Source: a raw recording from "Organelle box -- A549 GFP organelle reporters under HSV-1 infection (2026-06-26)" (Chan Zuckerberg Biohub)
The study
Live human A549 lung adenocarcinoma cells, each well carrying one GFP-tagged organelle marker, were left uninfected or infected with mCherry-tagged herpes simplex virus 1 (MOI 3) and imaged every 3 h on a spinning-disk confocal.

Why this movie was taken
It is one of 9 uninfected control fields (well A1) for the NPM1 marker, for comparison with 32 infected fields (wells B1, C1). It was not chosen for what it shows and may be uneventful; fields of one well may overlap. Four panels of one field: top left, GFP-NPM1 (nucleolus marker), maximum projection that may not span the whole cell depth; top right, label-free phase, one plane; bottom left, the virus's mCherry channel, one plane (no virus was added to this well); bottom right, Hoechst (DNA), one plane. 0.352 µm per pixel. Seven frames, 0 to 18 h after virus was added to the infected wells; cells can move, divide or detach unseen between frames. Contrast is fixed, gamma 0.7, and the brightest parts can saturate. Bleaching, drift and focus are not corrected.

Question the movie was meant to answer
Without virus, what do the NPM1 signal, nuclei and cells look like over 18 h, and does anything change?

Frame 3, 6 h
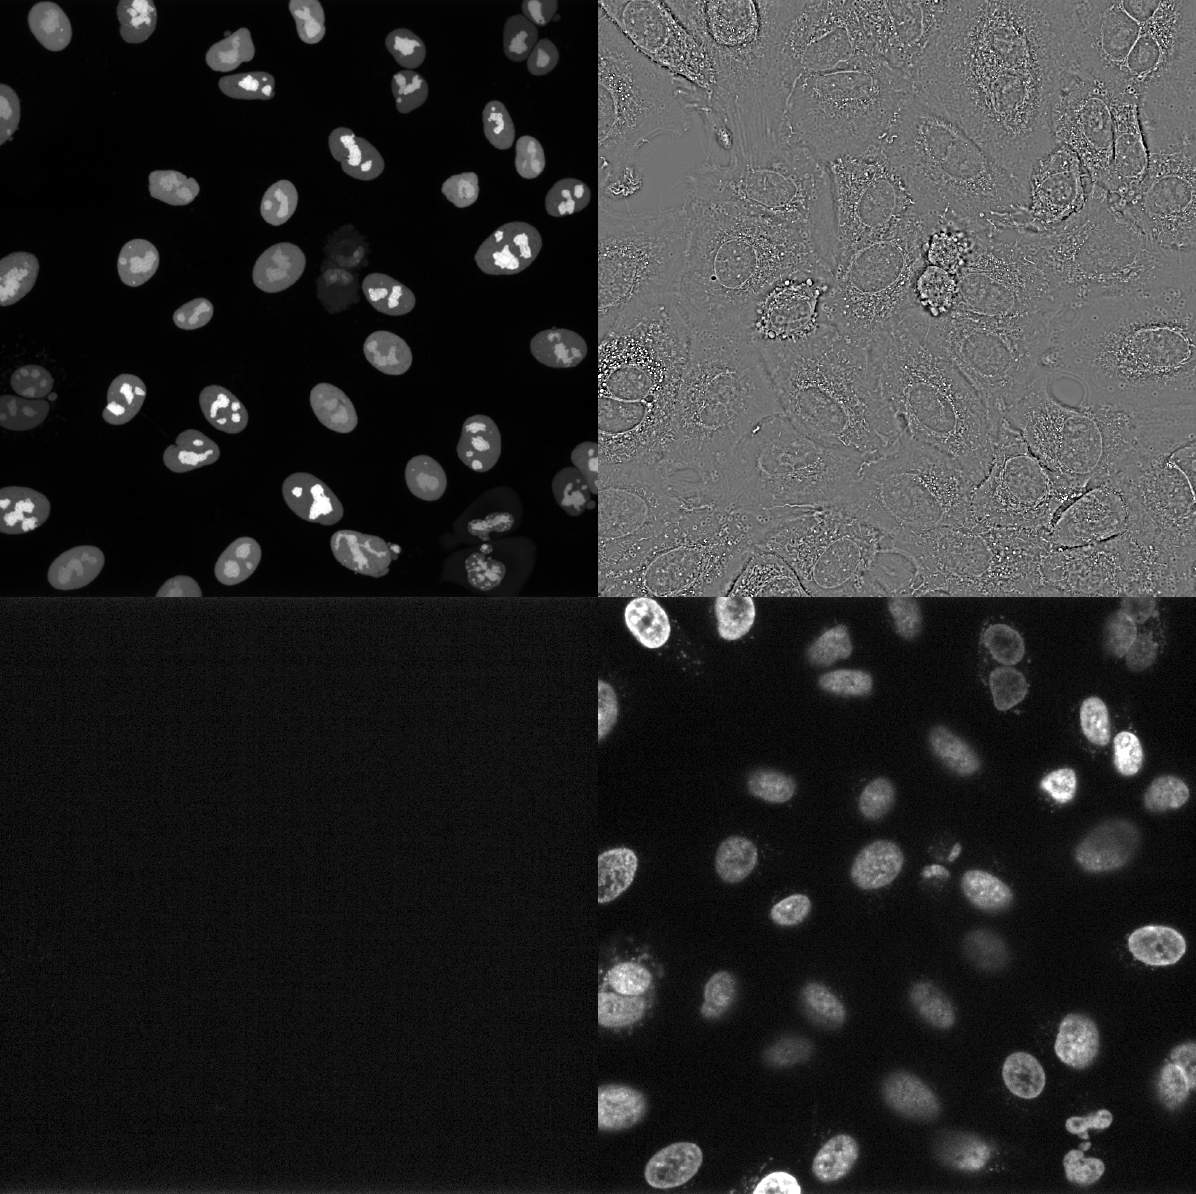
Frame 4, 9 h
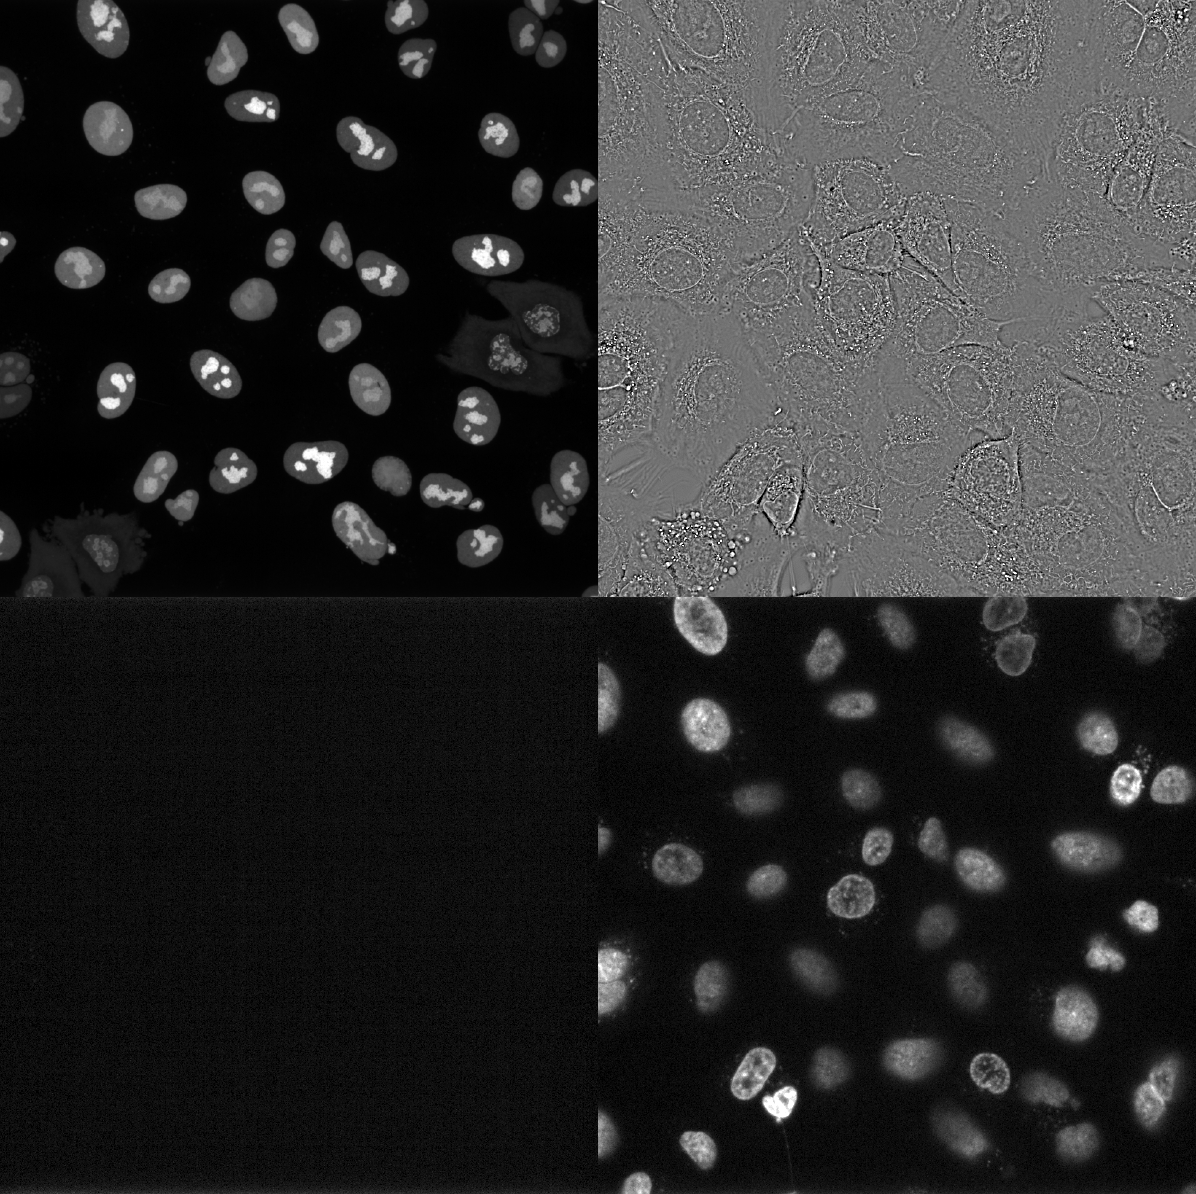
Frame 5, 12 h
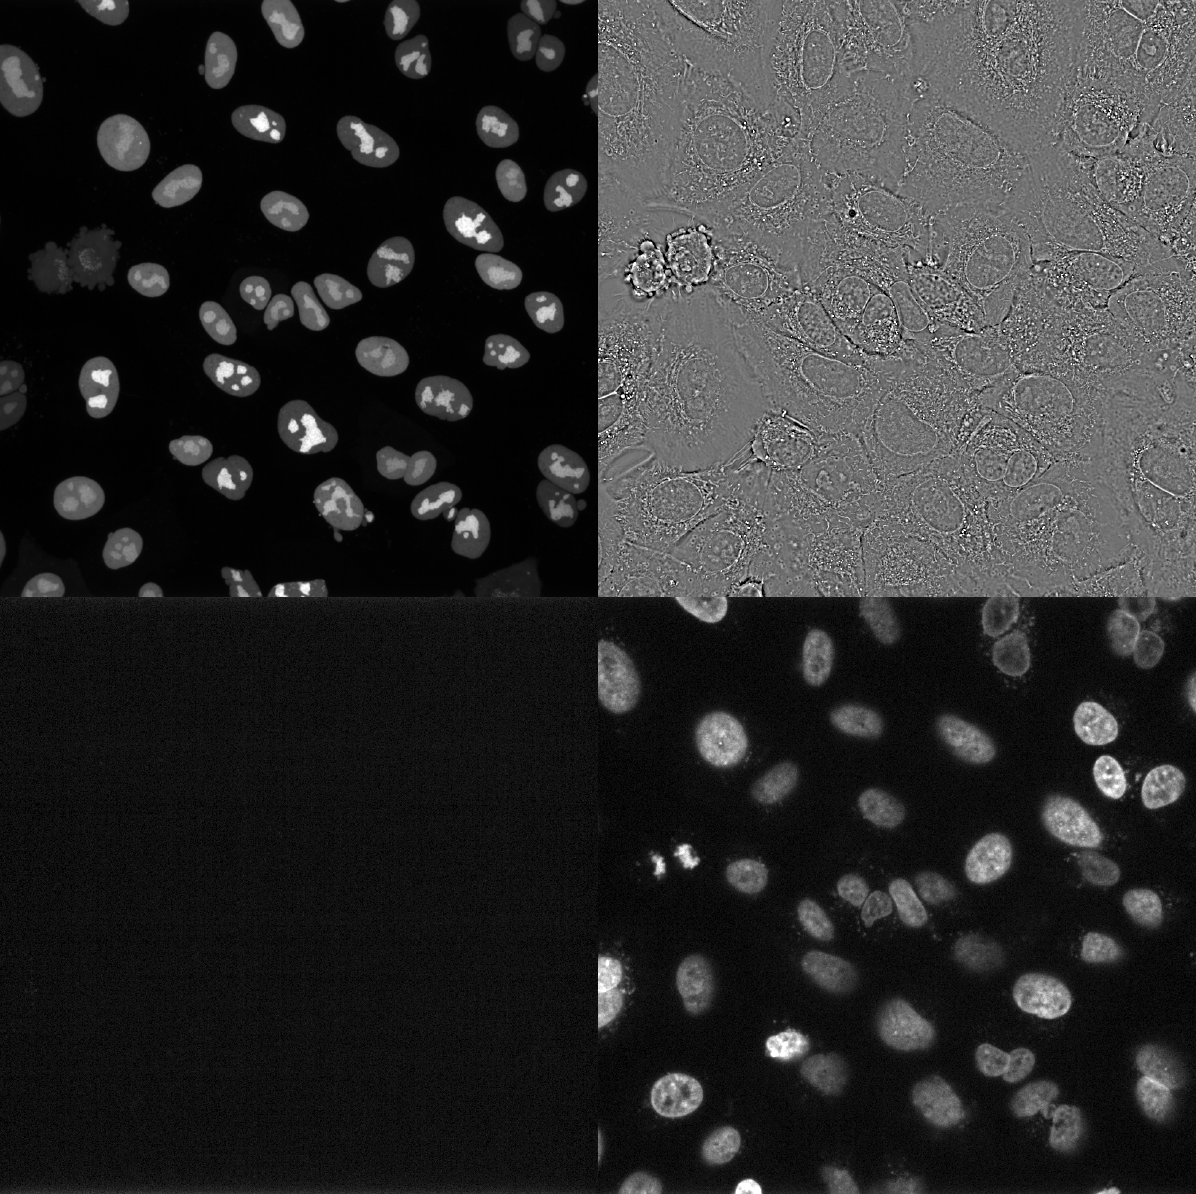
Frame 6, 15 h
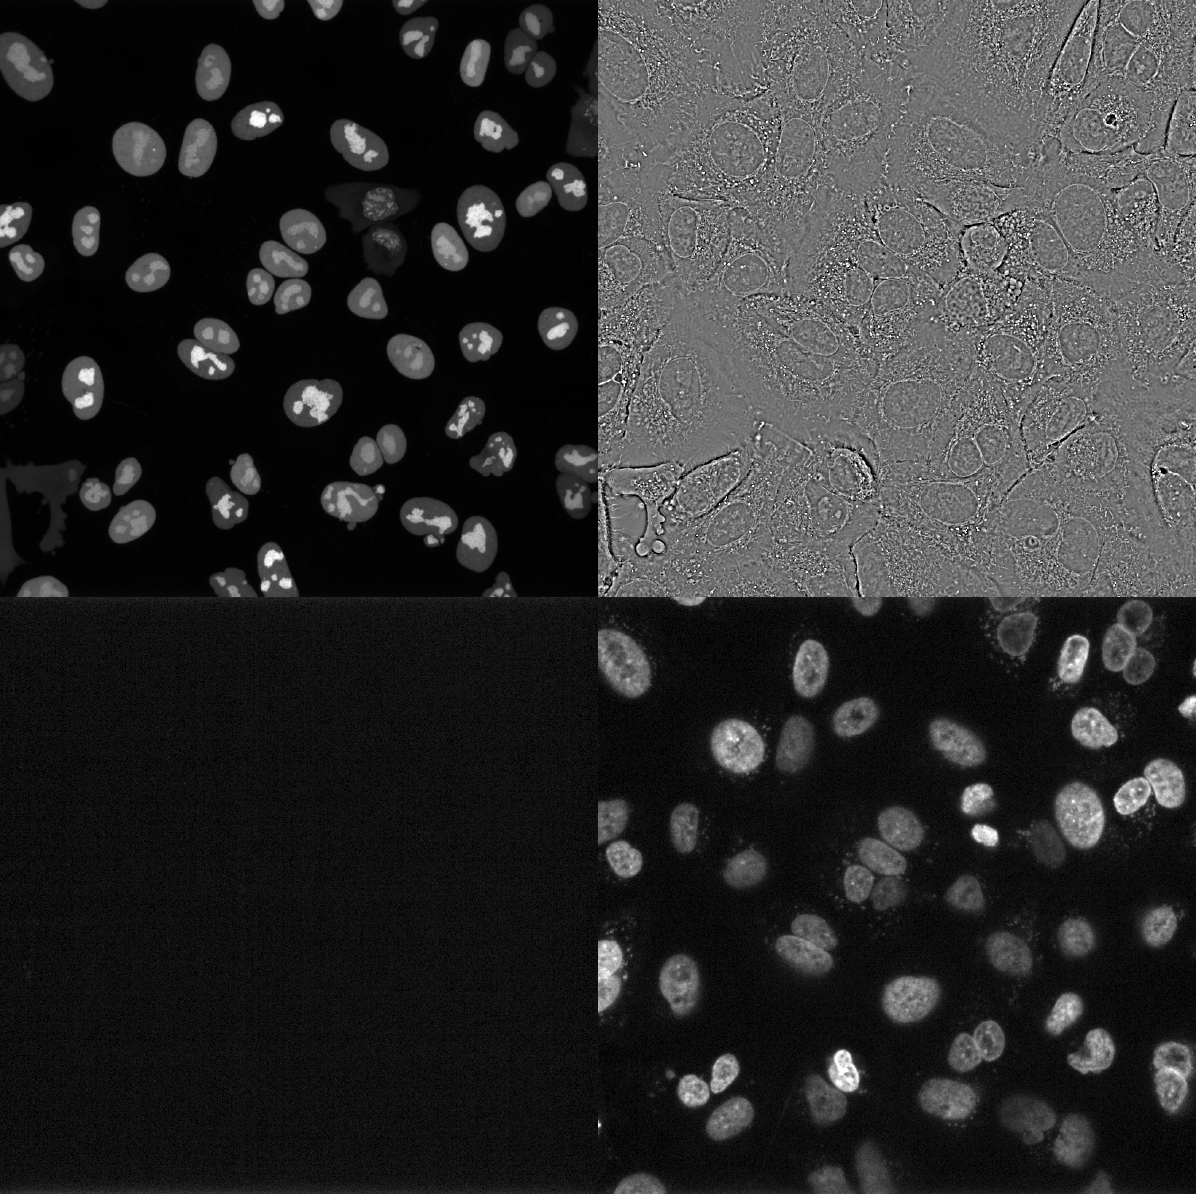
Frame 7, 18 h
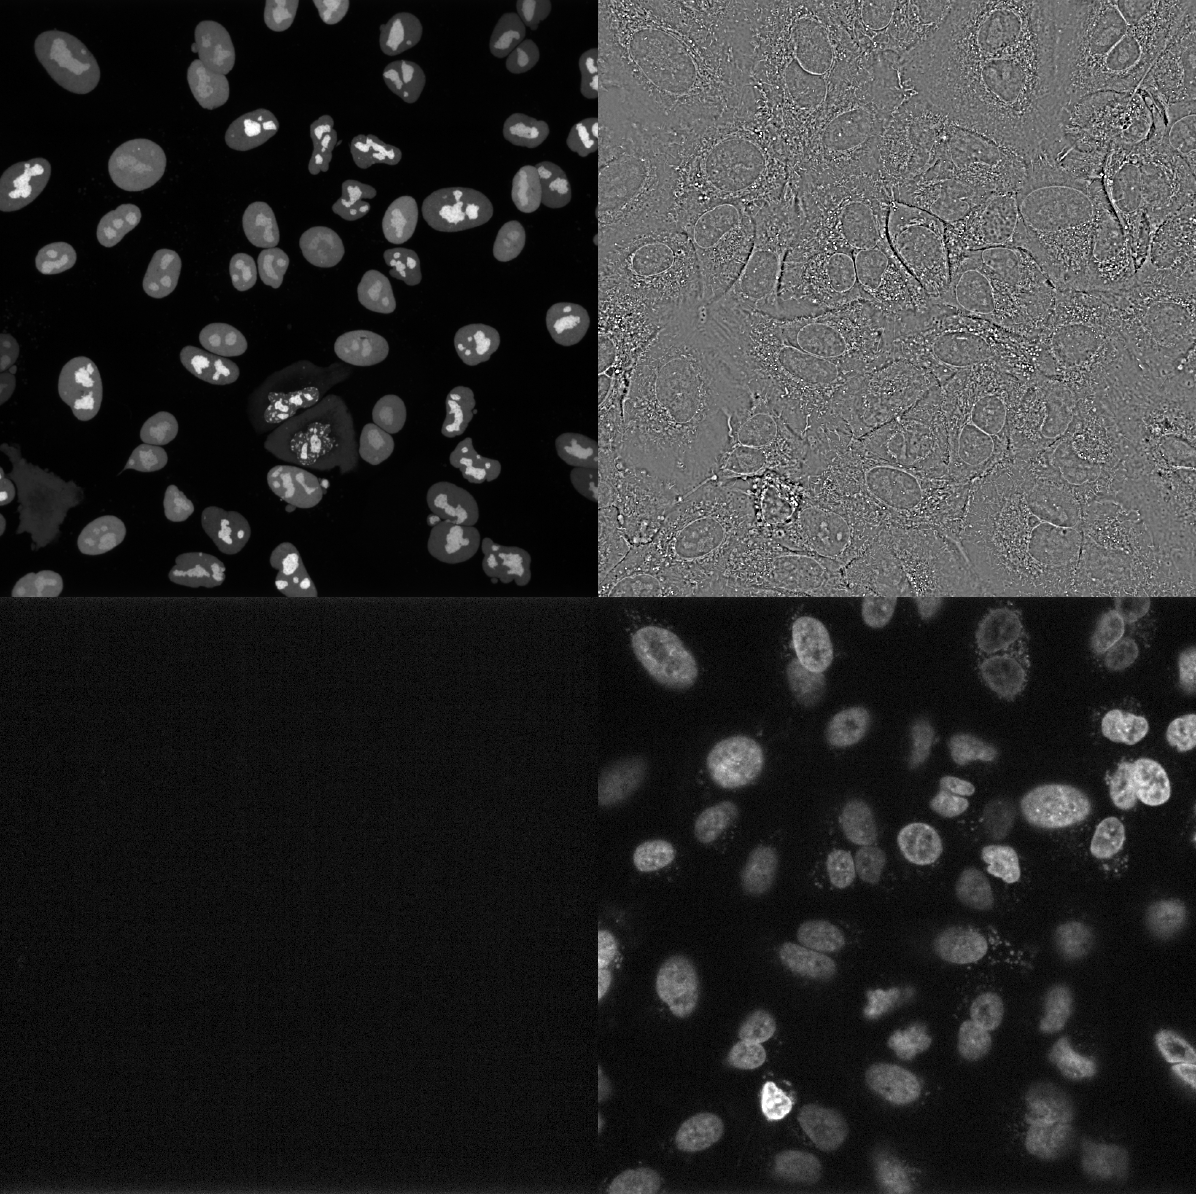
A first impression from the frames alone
Flat cell or fragment keeps GFP-NPM1 in its cytoplasm with no visible nucleus. Seen: at 15 and 18 h a flat, angular cell has even cytoplasmic NPM1. At 15 h it shows only a small DNA- and NPM1-positive body. At 18 h it lies largely in view with no nuclear Hoechst or phase outline. Known: daughters elsewhere in this movie return NPM1 to the nucleus by the next 3 h frame. Inference: this may be a cytoplast left by failed or asymmetric cytokinesis, or by tearing, whose NPM1 has no nucleus to enter. It stays spread and attached. The NPM1 forms no obvious bright condensate, which would fit NPM1 needing rDNA/rRNA to form nucleoli. The link to the 9 h pair is only positional.

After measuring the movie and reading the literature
Nucleus-free cell piece keeps a nuclear protein
In one of six movies, one flat piece of cytoplasm showed no nucleus in view at 18 h yet carried the nucleolar protein NPM1 throughout; it was probably left behind by a cell finishing division at the edge of the picture, but a thin tail leaves the field, so an unseen nucleus is not excluded.

The two tests that would settle this could not be run: viewing the tissue just beyond the left edge, and watching separation between 15 and 18 h. What follows rests on one object in one of six movies, with 0 of 5 repeats.

When a human cell divides, its nucleolus dissolves and NPM1 spreads through the cell, then returns to the new nuclei. In the one ordinary pair I measured, cytoplasmic GFP fell from 43 to 11 between 9 and 12 h.

At 18 h a flat, spiky object of 486 µm² carries NPM1 throughout, with no nuclear or nucleolar focus. Its Hoechst equals background, 13.8 against 13.7. Focus is an unlikely reason: 931 of 931 nucleus-frames in four controls were detected, and 29 of 29 whole NPM1 objects contained DNA, about 22 of them relevant cells. Projection can overlay cells but cannot hide a nucleus that it includes; depth outside the stack was not checked. Excerpting matters more, because a thin tail crosses the field edge.

I therefore simulated field edges across the 29 whole objects. No straight cut left as much nucleus-free cytoplasm (maximum 2942 px against 3926), and narrow contacts left at most 1295. This lowers, but does not remove, the off-field nucleus: single control cells can be large enough, and odd shapes were not modelled.

The first reader's account needs two corrections. The 9 h pair is not the source, since both daughters keep nuclei. And the 15 h object is not nucleus-free: it continues into edge cytoplasm with compact chromatin and un-imported NPM1, as in a cell leaving mitosis. Its small DNA body is not found at 18 h.

The inferred reading is that cytoplasm separated from that cell before NPM1 import. GFP is similar (49, then 55), the field did not shift, and two edge nuclei at 18 h hold NPM1 beside cleared cytoplasm. Against it, the gap to those nuclei dips only to 27, above background, the tail remains, and neither identity nor sisterhood was tracked. Unequal cytokinesis and tearing are untested. Absence of condensates may reflect missing nucleolar partners, dilution or mitotic modification; none was tested.

The record reports nothing like it. The nearest opened paper describes blebbisomes, which are nucleus-free but smaller, retraction-born and poor in nuclear protein. What would be new is NPM1 trapped in a post-mitotic fragment, which known import biology predicts.

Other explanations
1. Ordinary cell in mitotic exit with its nucleus beyond the left edge, about 27%. For: tail at the edge; 15 h chromatin at the edge; single control cells can be as large (for example 6479 px), so total size does not exclude it. Against: 0 of 29 simulated crops reached the object's nucleus-free area or matched its narrow contact. The test uses straight cuts, only about 22 relevant objects, and cannot model an unusual shape.
2. Near-chromosome-free daughter of an unequal division: a sub-case of the best explanation, about 10% overall. For: small DNA body at 15 h. Against: gone at 18 h; division unseen.
3. Nucleus out of focus inside the object: under 3% (931/931; no GFP nucleus either).
4. Dying fragment or blebbisome: about 5%. For: blebs at 15 h. Against: flat, about 25 µm equivalent diameter against up to 20 µm reported; no condensed DNA.
5. Product of the 9 h pair: rejected.

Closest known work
Nearest opened: PMC11906356 (passages): blebbisomes, nucleus-free organelle-rich fragments shed by normal and cancer cells. Same: large piece of cytoplasm without a nucleus; one video caption has the cell divide after release. Differs: average about 10 µm, up to 20 µm, released by retraction; contain much less nuclear protein, whereas this object carries NPM1 at the 15 h cell's cytoplasmic level. Left as new: only NPM1 being trapped in such a piece after mitosis, if the reading is right.
PMC3382600 (passages opened): asymmetric and multi-daughter divisions under confinement; unequal cytoplasm, but no nucleus-free piece in passages read.
PMC12341899 (passages opened): microsurgically enucleated amoebae migrate; different organism and method.
PMC11312075 (passages opened): NPM1 review; mitotic phosphorylation detaches NPM1 from the nucleolus; no cytoplast.
PMC7500557 and PMC5827731 (search openings only, checks, not opened): mass-enucleated cytoplasts; NPM1 phase separation.

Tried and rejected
Out-of-focus nucleus: rejected within the object (931/931 control). Hidden nucleus in the dark centre at 18 h: GFP 46 against 58 around it, Hoechst no higher than 16.0; rejected. Field drift: 0.5 px or less from 15 to 18 h; rejected. Origin in the 9 h pair: rejected. Anucleate already at 15 h: not supported. Small body persisting at 18 h: not found. Nucleus just off-field: tested by crop simulation, made less likely, not excluded. A_1_5 debris at 0-6 h: adjoins very bright compact DNA, probably apoptotic. The first object list was too loose and not used for rates. Not possible here: GFP z-stack, off-field tile, membrane label, finer time steps.

